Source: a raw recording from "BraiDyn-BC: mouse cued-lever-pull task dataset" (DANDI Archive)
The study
The dataset pairs wide-field calcium imaging of mouse dorsal cortex with behavioural measurements while 25 mice learn, over 15 sessions, to pull a lever after a tone for water. Mice were also imaged at rest and during sensory stimulation under anaesthesia.

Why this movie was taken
It is one of the resting-state recordings, made before the first training day; nobody chose it for its content. A head-fixed, awake male (VG1-GC#117, VGluT1-Cre::Ai162, 192 days old) could pull the lever freely, without tones or rewards. GCaMP6s in excitatory neurons is imaged through the intact skull and reports population activity, not single cells. Left panel: blue-excited fluorescence, fixed contrast. Right panel: blue minus violet dF/F (brighter = more active), against each pixel's 25th percentile in the clip, -5.6% (black) to +37.2% (white); some blood-flow signal remains on vessels. Olfactory bulbs are at top, visual cortex at bottom, left hemisphere on the left, though the picture may be rotated or mirrored. The clip covers 59.4 s of a longer recording in 199 frames, about 0.3 s each (9 raw frames averaged), so faster changes are blurred. Scale not recorded. Lever pulls: 15.0, 18.7-18.9 and 25.1 s; no licks detected. Load-sensor body movement (1 = session average) is highest in the 2 s bins from 14, 24, 26 and 58 s.

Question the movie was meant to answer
How does activity across the dorsal cortex vary over time and between regions at rest, and does it relate to spontaneous movement?

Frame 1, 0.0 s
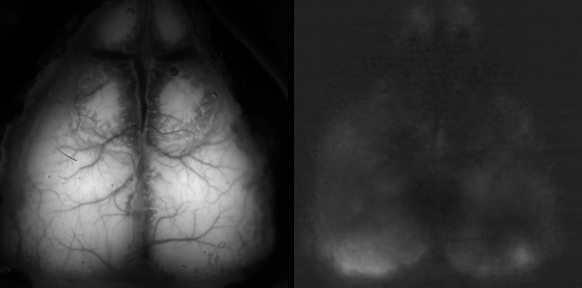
The dorsal cortex of an awake mouse is being read out through its intact skull: two hemispheres divided by the midline sinus, with olfactory bulbs in front, then frontal and motor areas, somatosensory cortex, retrosplenial cortex along the midline and visual cortex at the back. Excitatory neurons carry GCaMP6s, which brightens when spiking lets calcium in. Each pixel pools many cell bodies and much neuropil, and the sensor decays over roughly a second, so the signal is a smoothed measure of local population activity. These areas are linked by thalamic loops, long-range cortical axons and the corpus callosum, and in other awake mice their resting activity often rises on both sides together and follows arousal and movement. The recording asks whether that holds here, before training, around self-initiated lever pulls.

At the start the cortex is mostly quiet. Frontal, motor and most somatosensory areas sit near their own low baseline, and posterior midline cortex, probably retrosplenial, is lowest. Activity is concentrated in posterior visual cortex, as a broad band in the left hemisphere and a weaker, more lateral focus in the right. With no movement burst scored yet, this could be spontaneous or visually driven activity; one frame cannot say. The olfactory bulbs are slightly raised, perhaps through sniffing.

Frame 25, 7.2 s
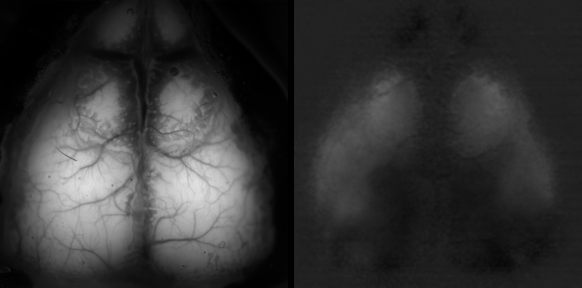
The cortex passes through two bilateral waves of activity that shift between areas, with no lever pull to account for them. The opening visual activity fades within about a second while frontal-motor and lateral cortex sink well below baseline. Central areas, probably limb and trunk somatosensory cortex with adjacent motor cortex, activate on both sides by 2.1 s, slightly more on the right, and have largely faded by 3.0 s. Frontal-motor and lateral cortex then surge within one 0.3 s step at 3.6 s, leading central cortex, and peak at 3.9 s at about 22% frontally. The lead passes backward: by 4.8 s activity is still nearly cortex-wide but strongest centrally, with the olfactory bulbs also raised. It has collapsed by 6.0 s, leaving frontal cortex below baseline and a small visual focus on the left. Now a weaker pattern links frontal-motor and lateral cortex, probably including face somatosensory areas, while posteromedial cortex is quiet.

The matching hemispheres suggest callosal coupling or shared thalamic and neuromodulatory drive. Whisking, sniffing or small postural shifts could contribute, but none is measured here, and this interval is not among the highest movement bins. Residual blood-flow signal may add to the broad rise, but the changing regional pattern argues for neural activity.

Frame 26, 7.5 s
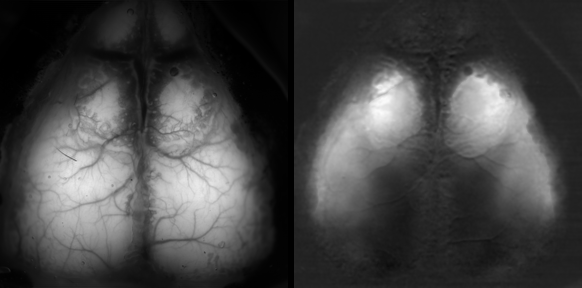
Frontal-motor and lateral cortex surge together in both hemispheres within a single 0.3 s step, amplifying the weak pattern already present at 7.2 s rather than recruiting a new one. The frontal-motor areas rise most, to about 30%, especially their lateral part on the left, and a band through lateral cortex, probably face and whisker somatosensory areas, follows more moderately. Retrosplenial and visual cortex stay close to baseline, so this is a selective anterior-lateral event, unlike the nearly cortex-wide wave at 4.8 s.

So fast a rise fits a synchronous burst of excitatory spiking; blood-volume changes usually take longer. Motor and sensory face areas are reciprocally connected, so a whisker, jaw or facial movement could engage both, but this is a guess: no lick or lever pull occurs here and whisking is not measured. A brief, bilaterally symmetric frontal-lateral flash also resembles the aberrant epileptiform events of some GCaMP6 lines (PMC5604087), which calcium imaging alone cannot exclude. Fine ripples along vessels show a slight tissue shift, which sharpens vessel outlines but is far too small to produce the surge.

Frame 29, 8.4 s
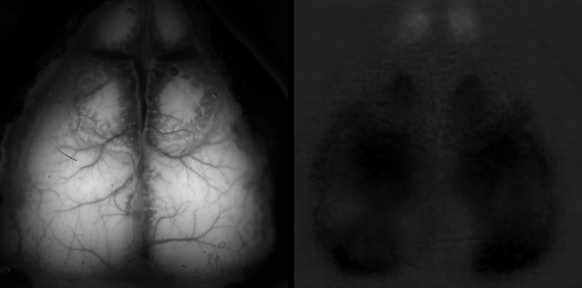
The frontal-motor and lateral burst ends almost as abruptly as it began, and the dorsal cortex drops into a bilateral low state. Both regions lose about half their signal by 7.8 s and keep only a faint frontal remnant at 8.1 s. By 8.4 s most cortex is below baseline, lowest in central, probably limb and trunk, somatosensory areas and in posterior visual cortex, while the posterior midline dips less. Activity fades in place rather than travelling backward.

Excitatory firing probably stopped nearly together, through local inhibition, reduced thalamic drive or the end of a small movement. Frontal signal halves in 0.3 s, faster than typical GCaMP6s half-decay in mouse cortex (means of 0.36-0.65 s in transgenic lines, PMC4177405), although values vary widely between cells. Firing must therefore have ended abruptly, and a delayed blood-volume rise that darkens the signal probably sped the fall and deepened the dip.

The olfactory bulbs brighten modestly as cortex falls, so the decline is not brain-wide; sniffing is a possible, unmeasured cause.

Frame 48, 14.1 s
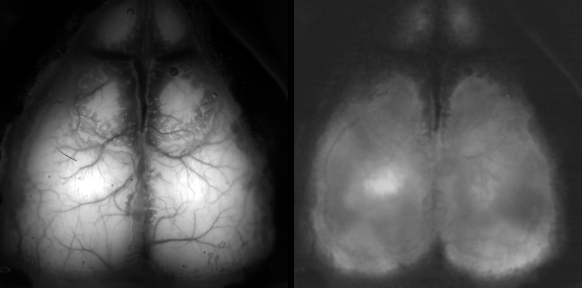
The cortex moves from its low state into a cortex-wide activation around the start of a high-movement period, about 0.9 s before the 15.0 s lever pull. It stays quiet until about 10.2 s. By 11.4 s, frontal-motor and lateral cortex have risen weakly on both sides, with brief lateral visual foci, and by 12.0 s two posterior midline strips, probably retrosplenial, have joined. By 13.2 s the frontal-lateral pattern has strengthened while central somatosensory cortex stays low. One step later, at 13.5 s, the whole dorsal cortex rises almost evenly, filling in the central and midline areas.

By 14.1 s the earlier pattern has reversed: central cortex now peaks in a focus probably within hindlimb or trunk somatosensory cortex, much stronger on the left, and posterior visual cortex is also high. The raw fluorescence brightens at the focus by a similar amount, supporting real calcium entry.

Sensory feedback from an asymmetric posture or limb movement could drive the focus, while arousal could lift the rest. The 2 s movement bins cannot show whether the cortex or the body led.

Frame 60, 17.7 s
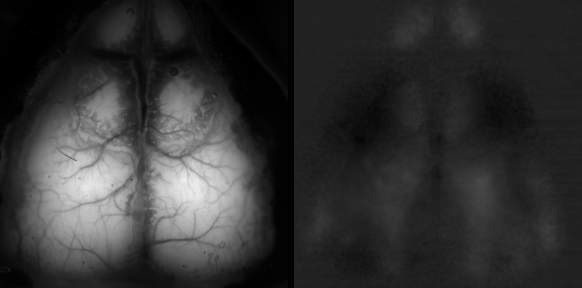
The cortex peaks around the 15.0 s lever pull, then drops into a low state. The left central focus strengthens by 14.7 s and its right counterpart joins, giving bilateral activity in probable hindlimb-trunk somatosensory cortex. This precedes the pull, so feedback from the pull alone cannot explain it; postural adjustment or other movement in this high-movement bin could contribute, with callosal or shared thalamic input engaging both sides.

The foci hold at 15.3 s and have lost only about a quarter of their signal by 16.2 s, when the olfactory bulbs, still climbing, reach their strongest signal, possibly through sniffing. At 16.5 s frontal-motor cortex rebounds within one 0.3 s step, so activity is more even, with the anterior frontal margins raised; darker vessels suggest residual blood-flow signal.

Most activity collapses by 17.1 s, after that movement bin ends. At 17.7 s lateral frontal-motor cortex is lowest on both sides, with faint parietal activity remaining. Reduced excitatory drive or lower arousal could explain this, while delayed blood-volume change may deepen the frontal dip.

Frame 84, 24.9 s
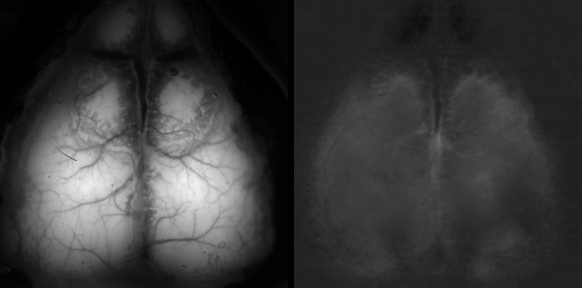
The cortex passes through another bilateral wave, this time around the 18.7-18.9 s lever pull. By 18.9 s central cortex leads, most strongly on the left, in a focus lying in front of the one seen at the 15.0 s pull and so probably nearer forelimb somatosensory and adjacent motor cortex; limb feedback or a motor command could drive it. Central activity lasts until 19.8 s with frontal cortex near baseline. At 20.1 s, about 1.2 s after the pull, frontal-motor and lateral cortex surge within one 0.3 s step to about 20% on both sides, a new event rather than a gradual spread. Facial or postural movement, or arousal, could trigger it.

The olfactory bulbs peak at 21.0 s, about a second after this surge, as frontal cortex drops through baseline, and by 21.3 s frontal and lateral cortex are well below it; delayed recruitment of the bulbs is possible. Cortex is nearly even at 22.5 s and lowest posteriorly at 23.7 s.

At 24.9 s, in a high-movement bin and 0.2 s before the next pull, cortex rises modestly and fairly evenly as the bulbs dip. The bright midline streak lies over the sinus, so blood flow or motion is likelier than local firing; the broad rise may be partly non-neural too.

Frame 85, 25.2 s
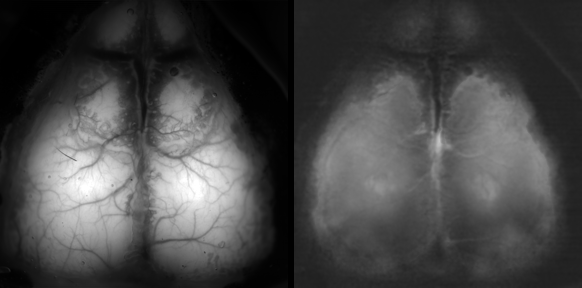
The cortex switches on across both hemispheres within 0.3 s of the 25.1 s lever pull, turning the faint, even rise at 24.9 s into broad activity. Frontal-motor and lateral cortex brighten together, and two paired central foci, probably hindlimb-trunk somatosensory cortex, stand out above them. They lie near those seen around the 15.0 s pull but are more equal between sides, and the right one was already faintly raised at 24.9 s. Posterior midline cortex, probably retrosplenial, and much of visual cortex rise less.

Excitatory populations are probably driven together by motor commands, limb and postural feedback, and arousal. Bilateral foci fit whole-body bracing better than one forelimb's movement alone, though this is a guess. The raw fluorescence also brightens centrally, supporting calcium entry. The still brighter sinus streak suggests that blood flow adds to the rise along the midline, and averaging prevents saying whether cortex led the pull.

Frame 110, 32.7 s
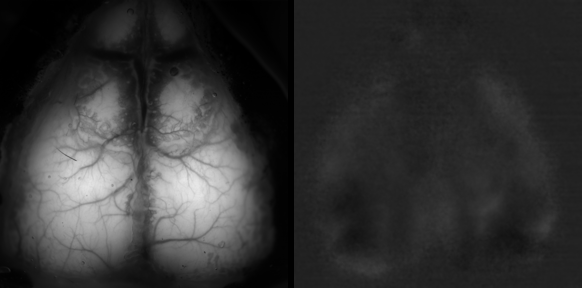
The cortex carries the activation around the 25.1 s pull into a high-movement period, then loses it and briefly returns to a frontal-lateral pattern. By 26.4 s activity has shifted backward: the central foci strengthen, more so on the left, where a band reaches posterolateral cortex, and visual cortex joins on both sides. Continuing limb, postural or whisker feedback and arousal could sustain this beyond the pull. The olfactory bulbs surge with cortex and remain strong at 27.6 s as cortex weakens, so the two can rise together but decay separately; sniffing is possible. The sinus streak has gone and vessels are dark, supporting its non-neural origin.

By 28.8 s the signal is low and fairly even. The bulbs dip below baseline at 30.3 s as faint lateral activity and a right visual focus appear. Frontal-motor and lateral cortex join bilaterally at 31.5 s, outside the highest movement bins, which suggests internal drive or unmeasured facial movement. At 32.7 s this has mostly faded, leaving posterolateral cortex lowest on both sides, through reduced firing or residual blood-volume change.

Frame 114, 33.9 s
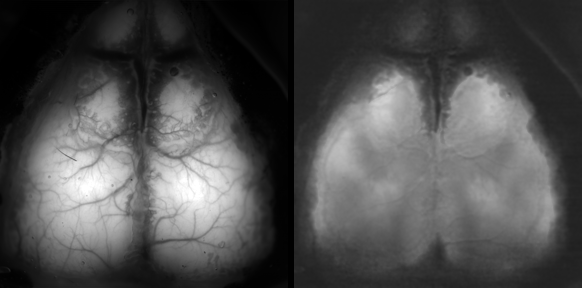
The cortex launches a near-cortex-wide activation without a lever pull and in one of the stillest movement bins of the clip. At 33.0 s it is still quiet, with a faint right central focus and the olfactory bulbs below baseline. By 33.3 s a weak rise covers both hemispheres, including posterior midline strips that are probably retrosplenial. Frontal-motor and lateral cortex then surge together by 33.6 s. By 33.9 s they lead, while paired central foci, probably hindlimb-trunk somatosensory cortex, stand out again and posterior visual cortex lags. The bulbs rise only modestly.

This layout resembles the one at the 25.1 s pull, so pulling is not required to engage it. Shared thalamic or neuromodulatory drive, with callosal coupling, could recruit both sides within about 0.6 s. With body movement at about a tenth of the session average, grooming or a large postural shift is unlikely, but a small facial or whisker movement could escape the load sensor. Raw fluorescence brightens as much as the corrected signal, supporting calcium entry, and the residual tissue shift is too small to add appreciably.

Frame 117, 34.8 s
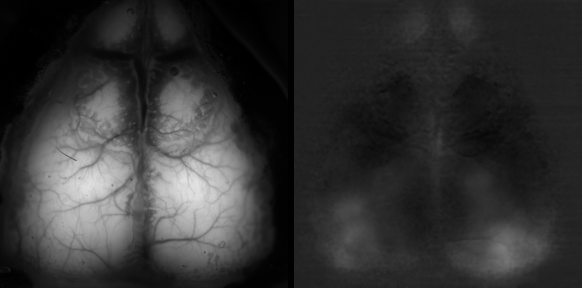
The cortex-wide activation collapses from the front while visual cortex becomes active, so activity ends up posterior. Frontal-motor and lateral cortex lose their lead by 34.2 s, when the paired central foci still stand out and a right visual focus with a small left counterpart emerges. By 34.5 s the anterior signal is nearly gone while the right visual focus has grown slightly. At 34.8 s frontal-motor and lateral areas are below baseline, and visual cortex remains active on both sides, more strongly on the right, with a left patch extending into posterolateral cortex.

The right visual area roughly doubles between 33.9 and 34.5 s as the front falls, so visual populations probably received separate, later drive, perhaps from eye movement, visual input or arousal through thalamus; none is measured here. The focus grows in place, so a wave travelling through the cortex between is less certain. The olfactory bulbs also outlast frontal cortex, brightest at 34.2-34.5 s.

The anterior signal falls by half or more in successive 0.3 s steps, faster than GCaMP6s usually decays, so firing probably stopped abruptly, with a blood-volume rise hastening the fall and deepening the frontal dip.

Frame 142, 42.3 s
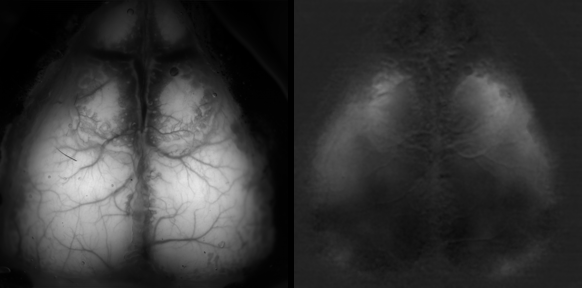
Visual cortex dominates the first two seconds of this interval, first on the right and then, much more strongly, on the left. The right visual focus flares at 35.4 s and fades by 36.0 s, when lateral visual cortex is among the darkest areas. At 36.3 s left visual cortex jumps within one 0.3 s step from below baseline to about 26%, filling its territory to a sharp border, with a smaller lateral focus on the right. It fades by about 37.2 s as the right side dips, so the hemispheres can separate. Lateralised visual input or an eye movement could drive it, though neither is measured; spontaneous firing is also possible.

The olfactory bulbs surge at 38.4-38.7 s with a weak cortical rise, broader on the right, that spares central somatosensory cortex; sniffing with mild arousal is possible. Posterior midline cortex, probably retrosplenial, brightens from 39.9 s, and at 40.5 s joins a brief bilateral rise of frontal, lateral and midline areas around low central cortex, gone by 41.1 s. A right visual focus returns at 41.7-42.0 s.

By 42.3 s frontal-motor and lateral cortex are strongly active on both sides without a pull or much movement, while central and posterior midline areas stay low, much as at 7.5 s. This recurrence suggests a preferred network state, perhaps engaged by facial movement.

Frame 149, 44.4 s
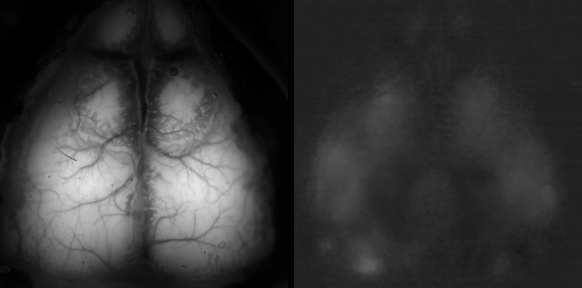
The cortex hands activity from the frontal-lateral network to posterolateral cortex, then to a left visual focus, without a lever pull. Frontal-motor and lateral areas peak on both sides at 42.6 s, frontally stronger on the right, and frontal cortex almost empties by 43.2 s, again at the fast limit of GCaMP6s decay, so firing probably stopped abruptly.

As lateral frontal cortex falls below baseline, deepest on the right, paired posterolateral patches, probably whisker barrel cortex, stand out and are clearest at 43.8 s. The left visual focus appears then, where signal was lowest at 43.2 s, and strengthens at 44.1 s with little on the right, so this is new, largely one-sided drive, perhaps visual or internal.

By 44.4 s frontal-motor cortex has returned weakly, more medially than the earlier surge. Barrel and whisker motor cortex are reciprocally connected in mice, so whisking could engage both, but it is unmeasured. Changing patterns of this kind are more credibly neural than a uniform rise, although blood volume may deepen the frontal dip.

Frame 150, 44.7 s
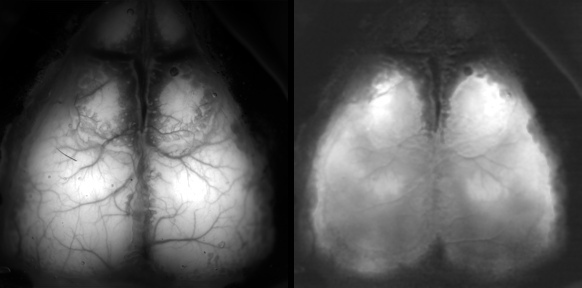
The cortex switches within one 0.3 s step from the weak, patchy state at 44.4 s to near-cortex-wide activation, with no lever pull and outside the highest movement bins. Frontal-motor cortex leads on both sides at about 34%, reaching the top of the display range in its anterolateral part, and lateral cortex follows. The paired central foci, probably hindlimb-trunk somatosensory cortex, reappear where signal was low just before. Retrosplenial and most visual cortex rise less, though the left posterior visual focus remains.

This repeats the layout at 25.2 and 33.9 s, strengthening the case for a recurrent network state that a pull may accompany but need not trigger. Shared thalamic or neuromodulatory drive, or a brief facial or postural movement, could synchronise excitatory firing this fast; blood volume usually cannot. An aberrant synchronous discharge, as reported in some GCaMP6 lines (PMC5604087), is another possibility. The olfactory bulbs barely change, so the drive is not uniform. Raw fluorescence brightens by nearly as much as the corrected signal, supporting calcium entry; the slight tissue shift sharpens vessels but adds little to the size.

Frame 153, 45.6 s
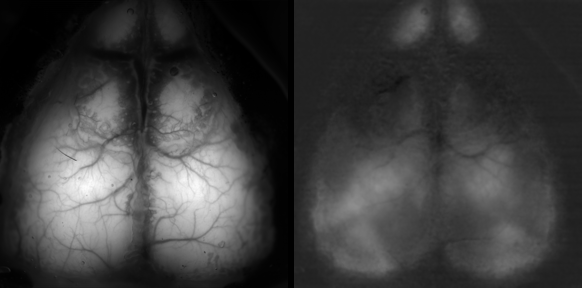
The cortex empties from the front while central and posterior areas hold on, so activity again ends up posterior without a lever pull, as it did from 33.9 to 34.8 s. Frontal-motor and lateral cortex lose much of their signal by 45.0 s, frontal cortex about half, just as the paired central foci, probably hindlimb-trunk somatosensory cortex, stay nearly steady. Their different timing argues against motion or blood flow alone and suggests separate, longer drive, perhaps postural feedback.

By 45.6 s lateral frontal cortex is near or below baseline. The left central focus has become part of an oblique band reaching posterolateral cortex, probably barrel or parietal, and visual foci stand out on both sides. These areas mostly outlast the decline rather than brighten, so longer-lasting activity explains this better than a travelling wave. The frontal fall is again at the fast limit of GCaMP6s decay, so frontal firing probably stopped abruptly, with blood volume hastening the drop.

The olfactory bulbs rise as cortex falls, possibly through sniffing.

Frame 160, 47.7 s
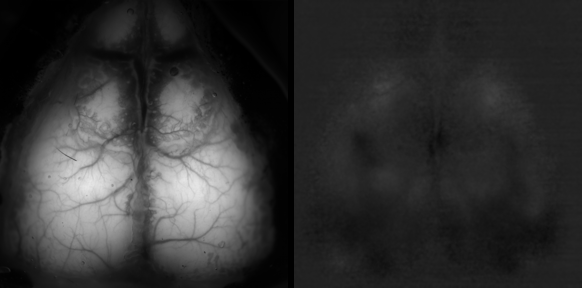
The cortex falls into another deep frontal low state, then resets quickly. From 45.9 to 46.8 s, signal in lateral frontal-motor cortex drops to the bottom of the display range on both sides, as it did near 0.9 and 8.7 s, and the dip spreads back through lateral cortex; the limit hides which low is deepest. It bottoms about 2 s after the 44.7 s surge in the areas that led it, somewhat later than the 1.2-1.5 s seen after the 7.5, 20.1 and 33.9 s surges. Such delays fit a blood-volume response imperfectly removed from the signal, and dark vessels support this, but reduced firing probably contributes.

Posterior activity meanwhile fades unevenly. The left band holds longest at its posterolateral end, probably barrel cortex, through 46.2 s, while faint paired central foci outlast it at 47.1 s. The olfactory bulbs peak at 46.2 s and then fall to baseline.

Frontal cortex rebounds within 0.3 s by 47.4 s, too fast for blood volume alone, so renewed excitatory firing probably adds to it. By 47.7 s weak bilateral frontal activity remains and visual cortex is low.

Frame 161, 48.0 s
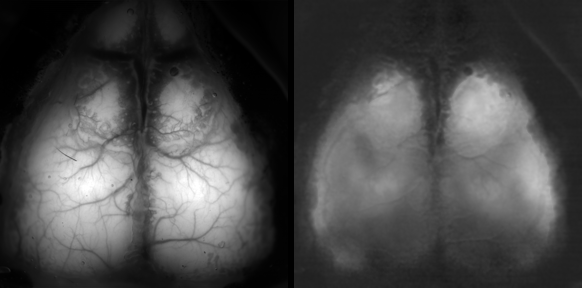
The cortex re-enters the near-cortex-wide state within one 0.3 s step, again without a lever pull, 3.3 s after the 44.7 s surge. It comes at the start of a 2 s bin in which body movement is slightly above the session average, so this burst, unlike the previous one, may accompany a modest movement. The weak bilateral frontal activity at 47.7 s was probably its leading edge: frontal-motor cortex now leads on both sides and lateral cortex follows. The paired central foci are present but weak, more distinct on the left. Visual cortex rises least, and the olfactory bulbs stay near baseline, so the drive is selective.

This time the right hemisphere is stronger in frontal-motor and lateral cortex, probably including face or whisker somatosensory areas. Shared thalamic or neuromodulatory drive could start the burst, with a one-sided facial or whisker movement biasing it, though neither is measured. A left somatosensory patch that was low before stays relatively low, so recruitment is uneven.

Raw fluorescence brightens in frontal, lateral and central cortex by the same amounts, with the same right bias, supporting calcium entry; the slight tissue shift cannot explain the size or the asymmetry.

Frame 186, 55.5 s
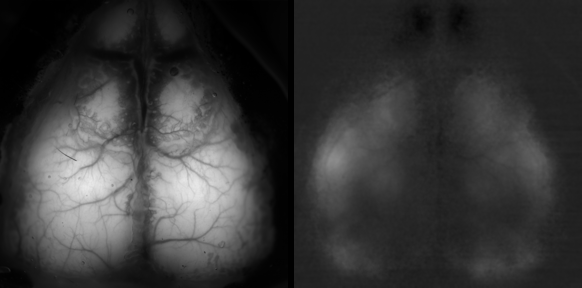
The cortex passes its activation from front to back more strongly than before, then falls quiet and returns to a lateral pattern, without a pull; body movement is slightly above average in the bin from 48 s and low afterwards. Visual cortex goes from least to among the most active areas by 48.6 s and peaks at 48.9-49.2 s near 30% on both sides. Central and parietal cortex rise with it, clearly more on the right, as lateral frontal-motor cortex fades. Here posterior areas brighten by several-fold rather than merely outlast the front, so sequential recruitment is more plausible than at 45.6 s; arousal, movement feedback, eye movement or visual input could supply it.

The olfactory bulbs climb more slowly and are highest at 49.8-50.4 s. By 51.6 s mainly the paired central foci and weak visual activity persist, and lateral somatosensory cortex dips.

At 54.3 s weak frontal-lateral activity returns while the bulbs and right visual cortex fall below baseline, through reduced firing or a vascular undershoot. It strengthens to about 12% at 54.6-55.2 s in a nearly still bin. By 55.5 s the visual dip has gone and lateral cortex, probably face or whisker areas, leads, especially on the left, perhaps with whisking.

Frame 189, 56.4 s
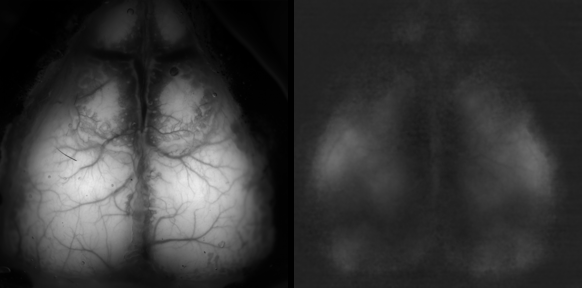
The cortex sustains its lateral activity for almost a second while the frontal part wanes, so the pattern narrows toward probable face and whisker somatosensory areas. The left side leads at 55.5 s, but the right strengthens until it is at least as active by 56.1 s, and both remain raised at 56.4 s. This shift in balance could reflect changing whisker or facial input on the two sides, with callosal exchange, though neither is measured and no lever pull occurs. A weak left central focus, probably limb somatosensory cortex, persists beside the lateral area.

Unlike the earlier surges, this activity declines slowly, as lingering GCaMP6s signal or continued firing would allow. Medial cortex and the visual foci dip at 56.1 s and recover by 56.4 s. Raw fluorescence dips equally and the tissue barely shifts, so motion is an unlikely cause; a brief drop in medial firing or a change in blood volume is likelier. The olfactory bulbs climb steadily from below baseline to slightly above it, perhaps through sniffing.

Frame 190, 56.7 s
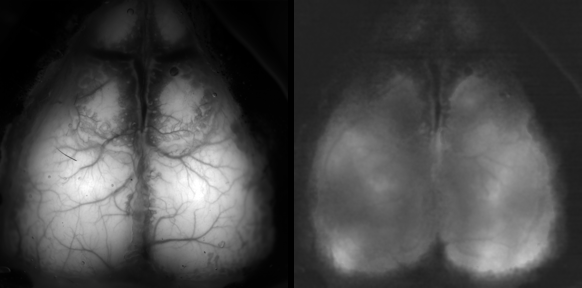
The cortex switches within one 0.3 s step to near-cortex-wide activation, but this time visual cortex leads rather than frontal-motor cortex. Posterior visual areas brighten most on both sides, across a broader territory on the right, building on the faint foci at 56.4 s. Central cortex, probably hindlimb-trunk somatosensory, joins bilaterally, and on the right it merges with an oblique band through somatosensory cortex. Frontal-motor cortex and the posterior midline, probably retrosplenial, rise less, and the olfactory bulbs only slightly.

So widespread activation does not always begin at the front here. Arousal through thalamic or neuromodulatory input could lift all areas, with eye movement or visual input favouring the back. There is no lever pull. Body movement in the bin from 56 s is already about the session average, roughly ten times that of the bin before, so movement may have started within it; the 2 s bins cannot say whether cortex led.

Raw fluorescence brightens in visual and central cortex, supporting calcium entry. The returning sinus streak suggests that blood flow adds to the midline signal, while no tissue shift is detectable.

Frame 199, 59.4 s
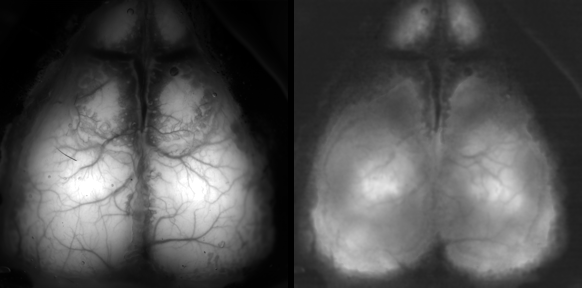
The cortex turns the visually led onset into its strongest sustained central activation of the clip, spanning the start of the 58 s high-movement bin without a lever pull. By 57.0 s visual areas, especially on the right, and central cortex have strengthened. At 57.6 s paired central foci, probably hindlimb-trunk somatosensory cortex, rival the visual signal, which on the right reaches the top of the display range. At 58.2 s the foci are still at their peak, nearly equal on the two sides, while visual activity has only begun to fade and frontal-motor cortex is low; by 59.1 s visual signal has dropped to about half or less.

Continuing limb or postural feedback probably sustains central firing, with arousal recruiting other areas. The rise begins before the bin, so preparation, arousal or earlier small movements are possible. The slow central decline by 59.4 s fits waning spiking plus GCaMP6s decay, though dark vessels show residual blood-flow signal. Visual and posterolateral cortex brighten again on both sides at 59.4 s, so activity is not simply fading everywhere.

The olfactory bulbs rise after cortex, from 57.6 s to a plateau at 57.9-58.5 s, perhaps through sniffing. Together with the events near 14 and 26 s, this links movement to prolonged central activity, whereas several brief frontal-lateral surges occurred outside the highest movement bins.

